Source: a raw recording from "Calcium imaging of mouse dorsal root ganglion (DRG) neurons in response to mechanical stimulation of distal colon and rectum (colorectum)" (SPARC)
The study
Colorectum, spinal nerves and ipsilateral T12 to S1 DRGs are kept connected ex vivo in warm Krebs solution. The collection was made to characterise colorectal afferents' responses to mechanical stimuli (distension, mucosal shear) and chemical stimuli (acidic hypertonic solution, inflammatory soup), and to map them across thoracolumbar and lumbosacral DRGs.

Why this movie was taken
It is one of many recordings, not selected for its content, and may be uneventful. It shows the L6 DRG of mouse 20200130 (female, 15.7 weeks, saline group). The file name indicates mucosal shear (fluid flow along the colorectal lining; 20-30 ml/min in the record). VGLUT2 sensory neurons express GCaMP6f, brighter when calcium rises; few of a ganglion's neurons serve the colon. Widefield. Top: fluorescence as deposited, reduced in size. Bottom: same field, aligned, each spot's rise over baseline relative to its surroundings (black none, white 4%), lightly smoothed; it hides field-wide changes, and focus shifts, movement or debris can light it up; rings or crescents are probably dust. 175 frames, 0 to 34.8 s, one kept in 12, so brief events can be missed. Stimulus times and scale are not recorded; the record's pixel size and frame rate do not fit this file.

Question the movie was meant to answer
Do any neurons in this ganglion change their calcium signal during mucosal shear, and if so which and when?

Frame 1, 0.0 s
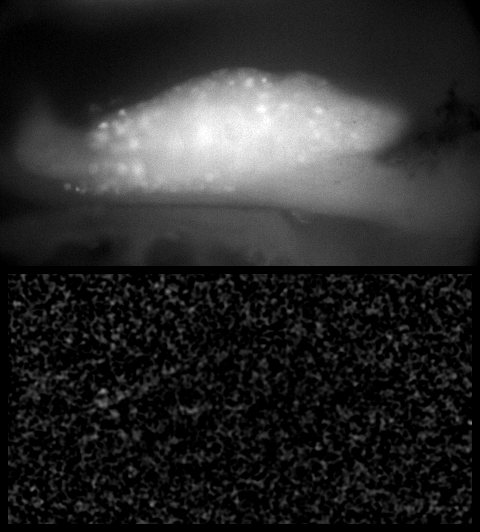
The L6 dorsal root ganglion houses the cell bodies of sensory neurons whose single axon splits, one branch running to peripheral tissue and the other to the spinal cord. Some L6 neurons supply the colorectum, in mice mainly through the pelvic nerve. When fluid shears the lining, mechanosensitive endings should depolarise and fire. Spikes reaching the ganglion can invade the soma and open voltage-gated calcium channels, and GCaMP6f in VGLUT2 neurons brightens as calcium enters; in this type of preparation it usually returns to baseline within 1–2 s (PMC6513768). The experiment asks which somata are recruited by flow; since colonic cells are under 10% of the ganglion (PMC6513768), most should stay silent.

At present the ganglion looks close to rest. Round somata stand out along its margins and at one end, while the centre is a diffuse glow from overlapping, out-of-focus cells and axons. Their steady brightness probably reflects indicator level, resting calcium and depth rather than firing. The change map is mostly noise, with a faint patch over the bright somata at that end, near the ganglion's edge. It could be slightly raised calcium in one or two neurons, but slight movement of bright cells would look alike, so one frame cannot identify a responder or say whether flow has begun.

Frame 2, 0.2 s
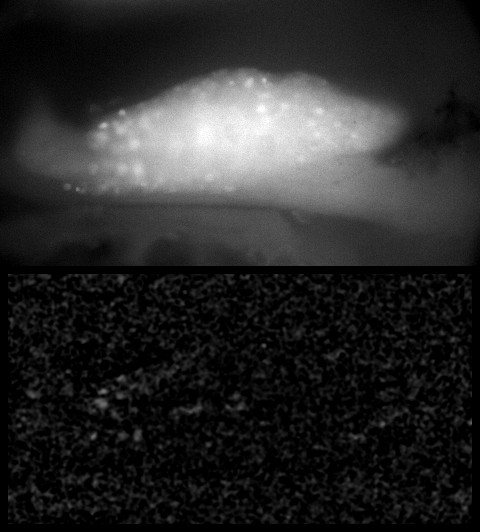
No neuron has yet given a convincing calcium response. The faint patch near the ganglion's edge persists and now resolves into two spots over bright somata. Several neighbouring bright somata at the same end are also about 1% above baseline, with fainter patches in the middle of the ganglion and toward its other end. The two edge somata were already this high in the first frame, so they have probably not just risen; that frame was only noisier.

Colonic afferents are a small minority, so shear would be expected to pick out scattered cells, each with a sharp rise of its own. An equal, already established offset across a cluster of the brightest cells fits better with the ganglion lying at a slightly different position or focus from its baseline; it has not moved between these frames. Low-level firing in several of these neurons remains possible. A real response should climb in one soma independently of its neighbours, then decay; nothing here shows that flow has begun.

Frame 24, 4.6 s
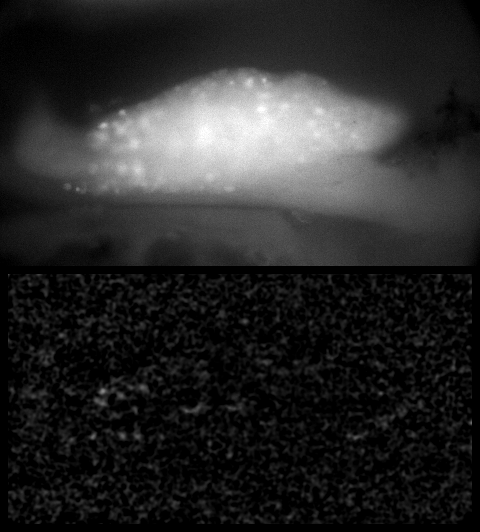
The ganglion stays quiet over these four seconds: no soma shows a calcium rise that climbs and decays on its own. The same group of bright somata at one end stays about 1% above baseline, with the fainter patches in the middle and toward the other end, and all only flicker within the noise.

That persistence argues against brief bursts, because GCaMP6f in these somata usually recovers within 1–2 s (PMC6513768). Steady firing could hold calcium up, but it would have to be matched in many neighbouring cells, which is unlikely for sparse colonic afferents. The ganglion also holds still throughout, so slow drift is not the cause; a standing offset in position or focus from the baseline fits better. The central patch is a crescent rather than a round soma, so it is probably dust.

Either flow has not begun, or it has not driven detectable somatic calcium here; neurons deep in the diffuse glow could still respond unseen.

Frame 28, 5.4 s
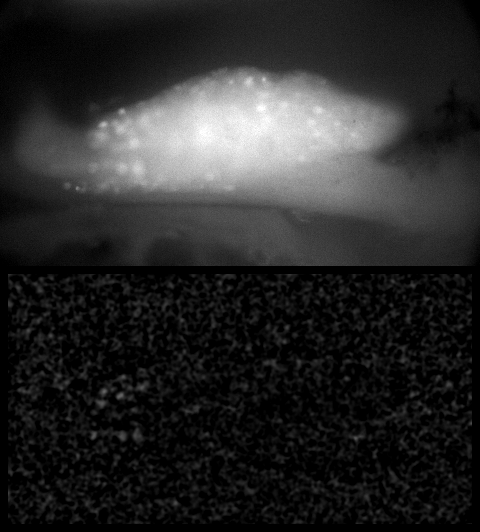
The ganglion begins to move near the end of this 0.8 s, and no neuron fires a recognisable calcium response. It is still until about 5.0 s and by 5.4 s has travelled roughly an eighth of a soma's width, as one rigid piece with the surrounding tissue. The bright somata at the blunt end stay close to 1% above baseline as a group, although the spot nearest the edge dims a little.

The central crescent and the faint patches toward the other end fade as the movement starts. That shared timing supports reading the crescent as dust seen through a displaced ganglion rather than calcium being cleared from separate cells.

The somata have not yet faded with it, so their elevation could still include a small sustained calcium rise; what they do as the tissue moves further will help decide. A pull from the fluid-filled colorectum through its nerve, as flow starts, could move the ganglion this abruptly, but that is a guess from timing.

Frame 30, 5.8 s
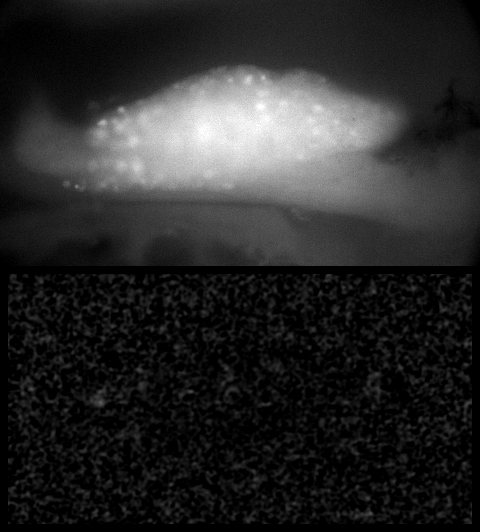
The ganglion is moving fast, and no neuron shows a clear new calcium rise. It slides by about a fifth of a soma's width between 5.4 and 5.8 s, together with the tissue around it, and the bright blunt-end somata lose contrast. Over the same 0.4 s most of their shared elevation falls by about half. GCaMP6f usually needs 1–2 s to recover in these somata (PMC6513768), so so many cells clearing calcium in step with a tissue shift is unlikely. The loss favours a focus or position offset over sustained firing.

One soma near the ganglion's edge stays about 1% up while its neighbours fade; it has not climbed, so it is not a responder.

In three other shear recordings from this ganglion the tissue also steps at about 5–6.5 s. This movement therefore probably marks flow starting in the colorectum and tugging on the attached nerve, although distension recordings also show small early shifts and no stimulus signal confirms it. If so, shear-driven cells should respond from now on.

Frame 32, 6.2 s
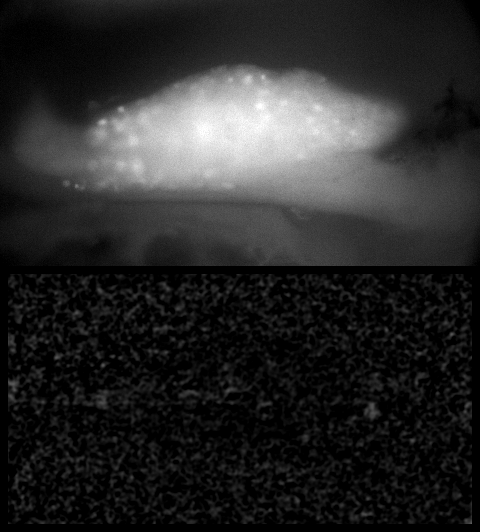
A possible calcium response begins at the ganglion's tapering end while the tissue finishes its main slide. A compact spot there climbs from a trace at 5.8 s to about 1% at 6.2 s, less than a second after the movement that probably marks flow onset. A mucosal or muscular-mucosal afferent, both of which respond to shear, would behave this way as spikes admit calcium.

The site lies near the ganglion's border, where displacement alone can change brightness, so movement remains a possible cause. But the tapering end moves rigidly with the rest of the ganglion, and a distinct soma close to the spot keeps its contrast, so local bending or refocusing has little support. No sharp soma is resolved beneath the spot; if it is a neuron, it probably lies below the focal plane.

The soma I was following at the blunt end does not climb and spreads into a less cell-shaped patch. Blunt-end somata keep losing contrast, and arcs brighten across the middle, both as expected from the shift.

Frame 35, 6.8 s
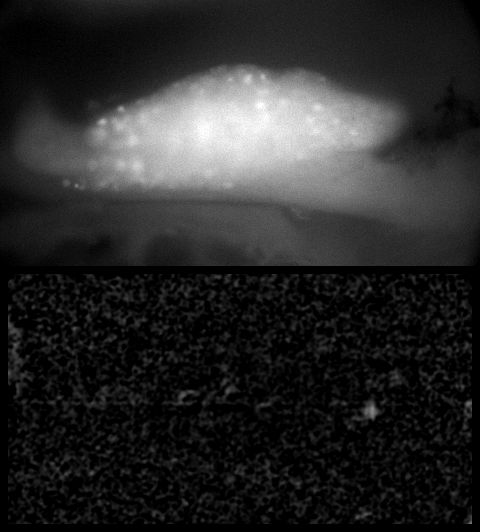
A neuron at the tapering end is probably raising its calcium. The spot climbs to about 2% over 0.6 s and stays compact and in one place, a time course that spikes admitting calcium faster than the soma clears it would produce. No distinct soma is resolved there, and the spot is broader than a sharply focused cell, as expected for a neuron lying deeper in the tissue.

Displacement is the main alternative, because the site is near dark neighbouring tissue. It now looks less likely: the ganglion has almost stopped, moving only slightly over this interval while the spot nearly doubles, and the tip travels rigidly with the rest. The same site also brightens for several seconds in a colorectal distension recording from this focal layer, when the ganglion barely moves. That points to a mechanosensitive cell here, perhaps a muscular-mucosal afferent.

Fainter spots appear beyond it along the tip. The central crescents and field-edge patches belong to the new tissue position, and the blunt-end soma I had followed sinks into the noise without a peak.

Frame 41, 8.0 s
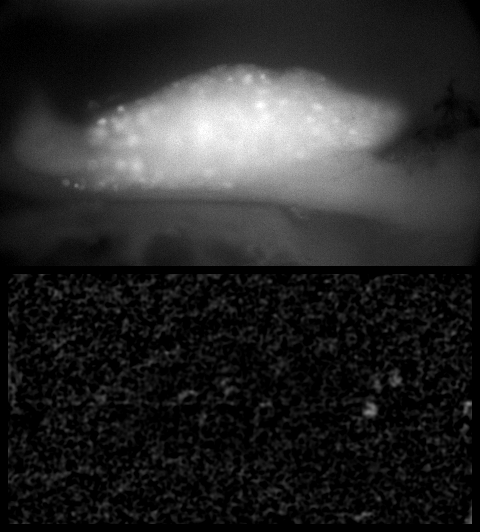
The neuron at the tapering end is probably holding its calcium up. The spot peaks near 2% at about 7.6 s, then slips slightly by 8.0 s. Since GCaMP6f in these somata usually recovers within 1–2 s (PMC6513768), a plateau of over a second implies repeated spikes, as in an afferent that keeps firing during sustained shear.

The ganglion creeps only slightly further over this interval and its crescents keep their strength. A standing displacement alone would give a plateau too, so the decisive observation will be what the spot does if the tissue stays where it is.

Two fainter sites further along the tip reach about 0.8–0.9%. The inner one, several cell widths from the main spot, flickers rather than holding steady, with sub-second rises since 6.4 s. It lies where a neuron brightens at each step of a distension recording from the same layer, so it may be another colorectal afferent firing sparsely. The outer one hugs the border, where edge effects are harder to exclude.

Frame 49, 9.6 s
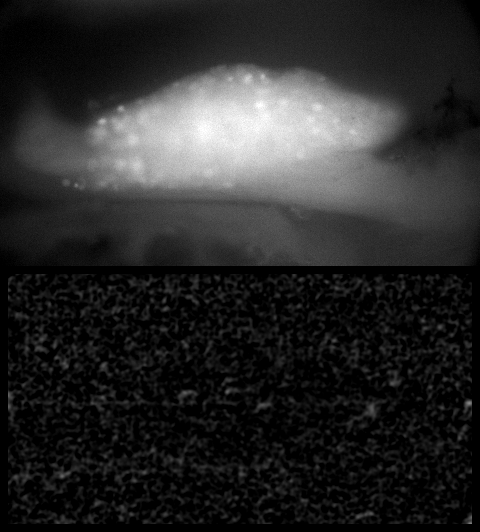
The neuron at the tapering end is probably slowing its firing and clearing calcium. The spot stays in one place and falls from about 1.5–1.6% between 8.2 and 8.8 s to about 1% at 9.6 s. A faint streak along the border lies beside it, but the spot's own centre does not migrate along that streak.

The ganglion has now settled: its position barely changes over this interval and the central crescents persist. A signal that rises and then falls while the tissue stays displaced cannot be explained by that displacement. Local bending or refocusing would have to act at the tip alone, yet nearby landmarks keep their position and contrast. A calcium response that began shortly after the probable flow onset is therefore the better reading, with firing that adapts while flow may still be running.

The inner neighbour gives another brief rise near 9.2 s. The visible somata elsewhere show no independent rise, so recruitment in view is sparse, as expected for colonic afferents.

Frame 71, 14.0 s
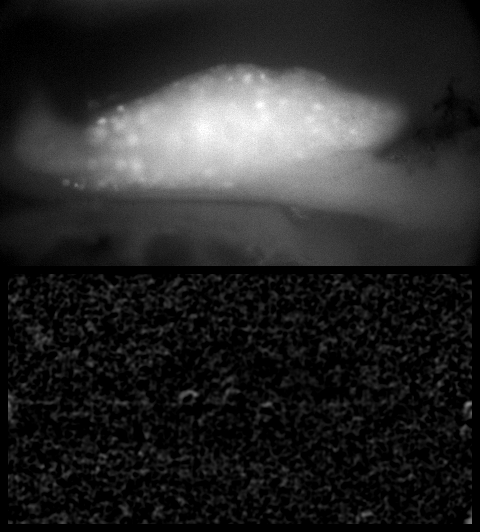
The neuron at the tapering end finishes its probable calcium response, and the ganglion returns to near quiet. Its spot drops to the noise by about 10.2 s and does not rise again by 14.0 s, giving one event lasting roughly 4.5 s from its start at 5.8 s. The last fall takes about a second and a half, close to the 1–2 s recovery reported for GCaMP6f in these somata (PMC6513768). A weak streak left along the border is probably an edge effect of the new tissue position.

The ganglion stays displaced throughout, and one central crescent closes into a clearer partial ring, as fixed dust would. The tip therefore faded without any matching movement.

The inner neighbour keeps giving brief rises, at about 12.4 and 13.2 s, each under 1% and less than a second long. They fit a few spikes at a time in a dim or deep cell. If flow is still running, any other drive is too weak or too deep to detect among the visible somata.

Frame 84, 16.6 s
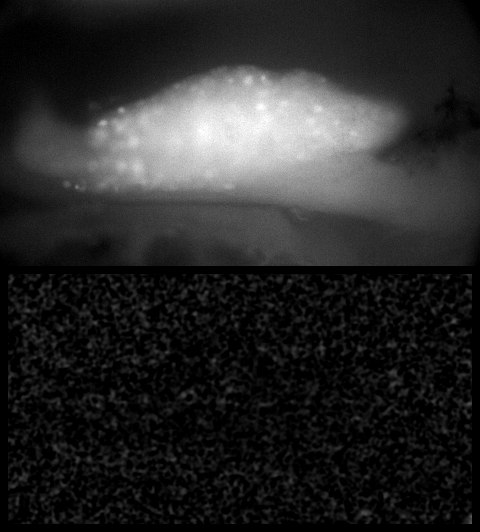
The ganglion moves again, and no soma gives a sustained calcium response. The visible somata keep their steady brightness from 14.0 to 16.2 s. The inner site at the tapering end gives one more brief rise of about 0.8% near 15.6 s, resembling its earlier ones, so occasional spiking there remains likely.

Between about 16.3 and 16.6 s the whole ganglion slides roughly halfway back toward its baseline position. The central crescents and the patches at the field's edges, stable until 16.2 s, nearly vanish together. Cells clearing calcium would not fade in step with patches outside the ganglion, so the crescents mark position, not firing.

The earlier signal at the tapering end had gone about 6 s before this return, which argues against displacement as its cause. Nerve tension, a colorectal contraction or bath flow could have moved the ganglion. The other shear recordings I compared show no such shift at this time, so it probably does not mark the end of flow.

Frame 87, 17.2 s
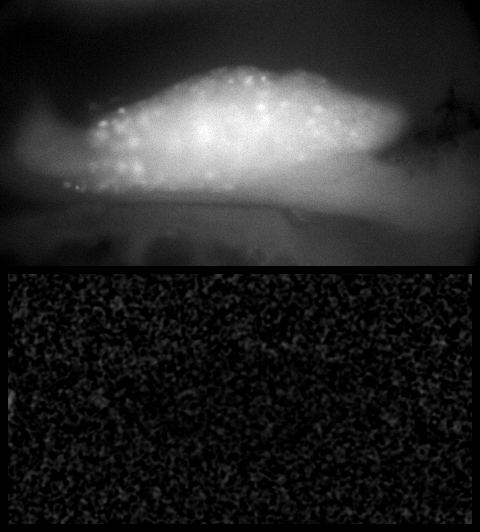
No neuron fires a recognisable calcium response over this 0.6 s, and the ganglion is still settling after its shift. A faint patch of about 0.6% builds from 17.0 to 17.2 s over bright somata at the blunt end, where the standing elevation lay before the movement that began at about 5 s. Firing in one of those cells could begin this way, but the ganglion is still sliding back toward that earlier position and the somata at that end regain contrast. A return toward the earlier focus or position explains both, supporting the offset reading of the first elevation.

A weak streak beneath the upper margin at 16.8 and 17.0 s largely fades by 17.2 s without taking a soma's outline, so it is not a candidate. The blunt-end patch would need to climb within one cell while the tissue is still to suggest a shear-driven afferent.

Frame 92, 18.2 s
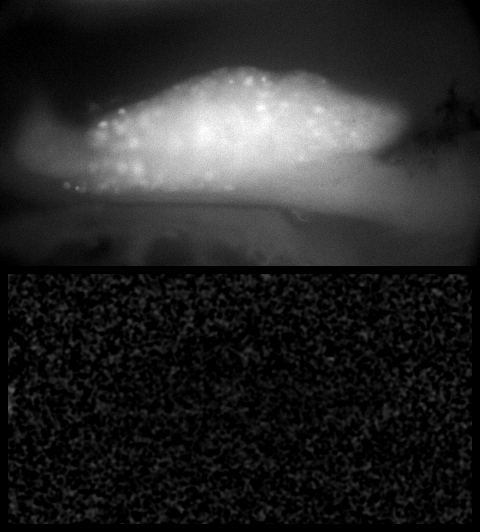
No neuron fires a recognisable calcium response over this second. The faint patch over the blunt-end somata holds near 0.6% until about 17.8 s and weakens toward the noise, never climbing within one cell. It therefore fails the test I set at 17.2 s.

A few spikes in one cell could leave so small a signal, but there was no sharp onset, and the ganglion creeps by a few per cent of a soma's width through the same interval. Residual settling after the 16.6 s movement remains the likelier explanation. The patch at the nearby field edge does not follow the same course, so it need not share one cause.

A weak patch near the bright somata under the upper margin flickers at 17.6 and 17.8 s without lasting. The visible somata are quiet again, with no sign of recruitment by shear.

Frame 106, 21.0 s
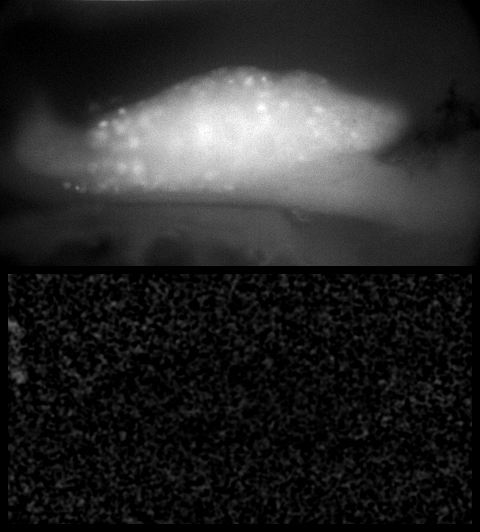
No visible soma gives a sustained calcium response over these 2.8 s, but a small brief rise appears at the tapering end. At about 20.2 s the inner tip site brightens by nearly 1% for less than a second. It is the site that has flickered since 6.4 s, and the tissue moves little, so a few spikes in a dim or deep neuron explain it better than displacement.

The other somata keep their steady brightness with the change map at noise level. Because the tissue lies near its baseline position, this is a clean test: a response of about 2% lasting a second or more in a superficial soma should stand out. Shorter or weaker volleys, or firing in deep cells diluted by the diffuse glow, could still be missed.

The field-edge patch beyond the blunt end comes and goes and is strong at 21.0 s. With no soma there and the ganglion nearly still, it is probably an edge effect or out-of-focus material.

If flow is running, it recruits few of the cells in view.

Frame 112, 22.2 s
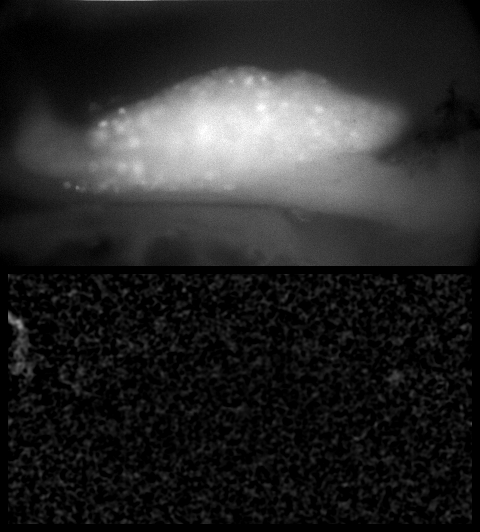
No visible soma fires a recognisable calcium response over this 1.2 s, but a weak signal of nearly 1% appears at the outer edge of the tapering end. It emerges at about 22.0 s and is still there at 22.2 s. It lies several cell widths beyond both the early response and the flickering inner site, at the outermost patch first seen near 8 s, so it is not a second response from the early candidate.

The ganglion moves almost not at all while it appears, so a new shift is not the cause. A neuron near the tip starting to fire could look like this. But the spot hugs the ganglion's dim border, its outline is irregular and no soma is resolved beneath it, so edge brightness or scattered light remains as likely. The visible somata stay steady. The patch at the far field edge strengthens too, but it lies outside the ganglion and says little about these cells. Nothing links the tip signal to shear.

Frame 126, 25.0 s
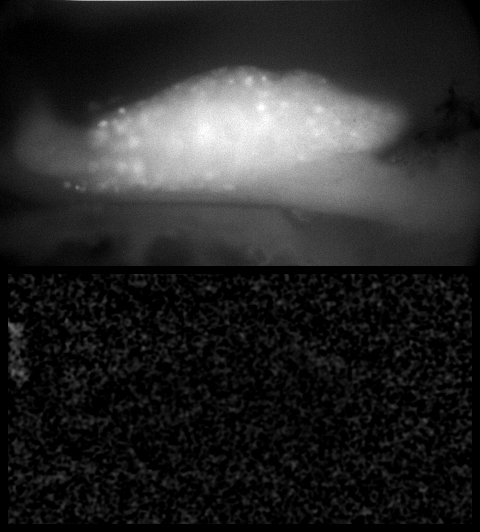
No visible soma fires a recognisable calcium response over these 2.8 s, and the signal at the outer edge of the tapering end fades without growing. It holds near 0.6% to about 23.2 s, then sinks toward the noise by 24 s. It never sharpened into a soma-sized outline. A cell clearing calcium after a few spikes could fade this quickly, but at this size, over the dim border, it does not identify an afferent. The ganglion is almost still, so movement does not explain the fade either.

The field-edge patch persists while the tip signal disappears, so the two do not share a simple cause.

At 25.0 s a very faint, diffuse patch appears near the somata between the centre and tapering end. It is barely above flicker and spreads beyond a single cell, so it would need to persist and sharpen over one soma to suggest recruitment by shear.

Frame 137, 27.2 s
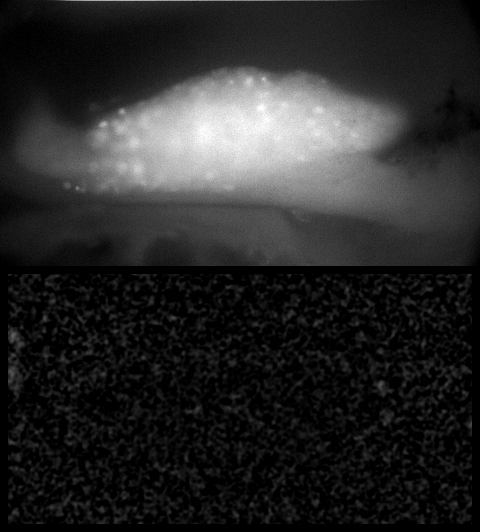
The inner site at the tapering end gives two brief calcium-like rises, while the visible somata stay steady. It brightens by about 0.8% near 26.0 s and again near 27.2 s, each for less than a second, over the spot that has flickered since 6.4 s. This is not the site of the larger 6–10 s response but a neighbour several cell widths away, where a neuron brightens with each step of a distension recording from the same layer. Sparse firing in a dim or deep afferent is therefore the likelier cause. A fainter patch nearby toward the lower border at 27.2 s is within the noise.

The ganglion starts to shift again between 26.8 and 27.2 s. The first rise came before this movement, so movement does not explain it. Other shear recordings of this ganglion also step at about 27–28 s, so this probably marks flow stopping, though no stimulus signal confirms it.

The faint patch at 25.0 s never sharpened over one cell.

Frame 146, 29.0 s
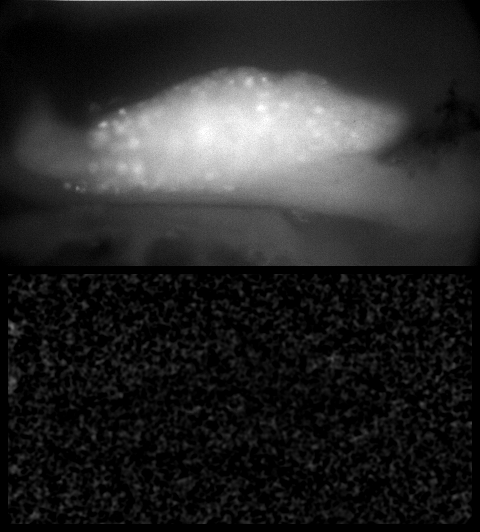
The ganglion finishes a small shift, and no neuron fires a recognisable calcium response over this 1.8 s. The whole tissue moves about a tenth of a soma's width between 26.8 and 29 s, toward the position it held at the start. That partial return fits the colorectum relaxing as flow stops, which is a guess from the timing shared with other shear recordings.

The inner tip site loses its brief rise by about 28 s and stays at the noise level. A sub-second signal of that size fits a few spikes, but it is too small to show how the cell responded to the shear itself.

The other visible somata keep their steady brightness, and the shift is too small to hide a large, sustained response in a superficial cell. A faint fleck appears under the upper margin toward the tapering end at 29.0 s, near 0.8%, but it is barely above noise and not clearly centred on a soma. It would have to persist and grow to count.

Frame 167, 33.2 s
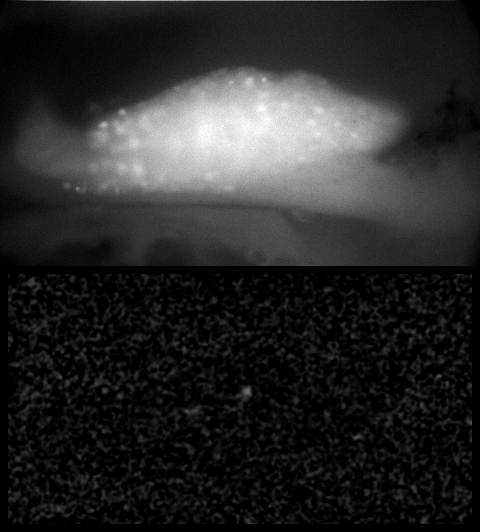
A neuron in the middle of the ganglion is probably raising its calcium. A compact spot emerges from about 32.0 s and reaches about 1.5% on the map by 33.2 s. A soma could brighten like this if repeated spikes opened its calcium channels, and the rise is soma-sized and isolated, unlike the shared changes over the blunt-end cells.

The ganglion has held still since about 29.6 s and the nearby crescents have stayed at a steady faint level, so movement or focus shifting a dust pattern does not explain an onset at 32 s. The spot also lies outside the crescent's ring. No distinct soma is resolved beneath it in the diffuse glow, and it looks slightly broader than a cell in focus, so a deeper neuron is the best reading; a particle drifting in is less likely but not excluded.

The inner tip site also gives brief rises near 31.2 and 32.4 s. If flow stopped near 27 s, the central rise came about 5 s later, so it would not be a direct response to shear.

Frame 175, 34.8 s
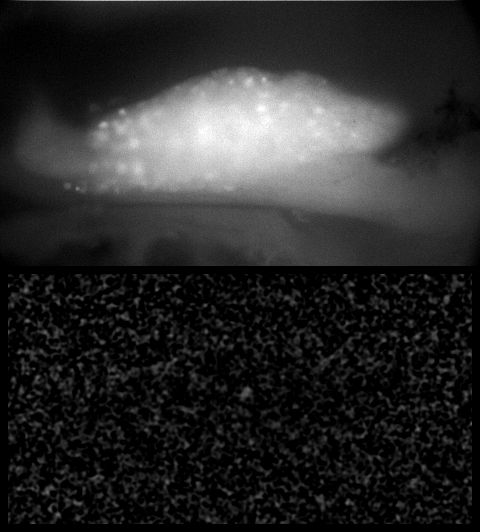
The neuron in the middle of the ganglion probably holds its calcium raised until the recording ends. The spot stays compact and in one place at about 1.5%, is highest around 33.4–34.0 s and has eased only slightly by 34.8 s, when the map is also noisier. GCaMP6f in these somata usually recovers within 1–2 s (PMC6513768), so if a soma lies there, repeated spiking must be holding its calcium up. Recovery is not recorded. The ganglion stays still and the nearby crescents do not change with the spot, so displacement remains a poor explanation.

The other visible somata stay quiet. Across the movie, the best candidate for a shear response is the cell at the tapering end, active from 5.8 to about 10 s after the movement that probably marks flow onset. The inner tip cell fired only briefly, and the central cell rose late. None has a sharply resolved soma, and without flow times none can be proved shear-driven. The silence elsewhere could reflect few colonic afferents in view, or responses too weak or deep to detect.

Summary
Sensory neurons in the L6 ganglion carry signals from colorectal endings to the spinal cord. Spikes that invade a soma admit calcium, which GCaMP6f reports as a rise and, in this type of preparation, a recovery within 1–2 s (PMC6513768). Over 34.8 s most visible somata kept a steady brightness.

The ganglion lay still until about 5.0 s, then slid by about half a soma's width, mostly by 6.2 s. A weak shared elevation over the blunt-end cells (0–5.4 s) faded with this movement, so it probably reflected position or focus. At 5.8 s a spot at the tapering end began to rise; it peaked near 2% at 7.6 s and was gone by about 10.2 s while the tissue stayed displaced. A neighbouring site flickered briefly from 6.4 to 32.4 s. The ganglion moved about two-thirds of the way back at 16.3–18 s and shifted slightly again at 26.8–29 s. With the tissue still, a spot in the middle rose from 32.0 s to about 1.5% and persisted to the end.

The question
Probably yes, for one neuron or a very few. The best candidate lies at the tapering end (5.8–10.2 s). Movement does not explain its fall, and its site also brightens in a distension recording of the same layer, so it is probably a mechanosensitive cell below the focal plane. Its neighbour (6.4–32.4 s, brief rises under 1%) brightens with each distension step and is probably an afferent firing sparsely. The central spot (32.0 s to the end) is probably a calcium rise too. Flow times are not recorded, but three other shear recordings show tissue steps at about 5–6.5 and 27–28 s, matching the first and last shifts here. If these mark flow on and off, the tip cell responded within a second of onset and the central cell rose about 5 s after flow stopped. No superficial soma showed a sustained, independent response of 2%. Brief volleys, deep cells and afferents in other ganglia could have been missed.

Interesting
1. The tapering-end cell seems to respond to shear and, in another recording, to strong distension. In the mouse, muscular-mucosal afferents answer both and run in the pelvic nerve (PMC6288476), so it may be one. Confidence is moderate that it is a neuron, low for its class. Confocal or two-photon imaging at its depth, with a flow trigger and graded pressures, would test this.

2. The central cell rises late, with no movement. It could be firing after flow stops, or spontaneously; drifting debris is less likely. Confidence is low to moderate. Longer recordings with and without flow would show whether the rise repeats.

3. The ganglion moves at about 5, 16.3 and 27 s. The first and last probably follow flow starting and stopping; the middle one has no match in the other shear recordings and might be a colorectal contraction. Recording flow, colorectal pressure and ganglion position together, then relaxing the smooth muscle, would separate these.

4. Small round bodies just beyond the blunt end's lower margin move with the ganglion and stay quiet here. In another shear recording a cell at or close to the outermost one gives repeated transients of several per cent, so at least one is probably an active sensory neuron rather than debris. Confidence is moderate. Neuronal staining and electrical nerve stimulation would confirm it.

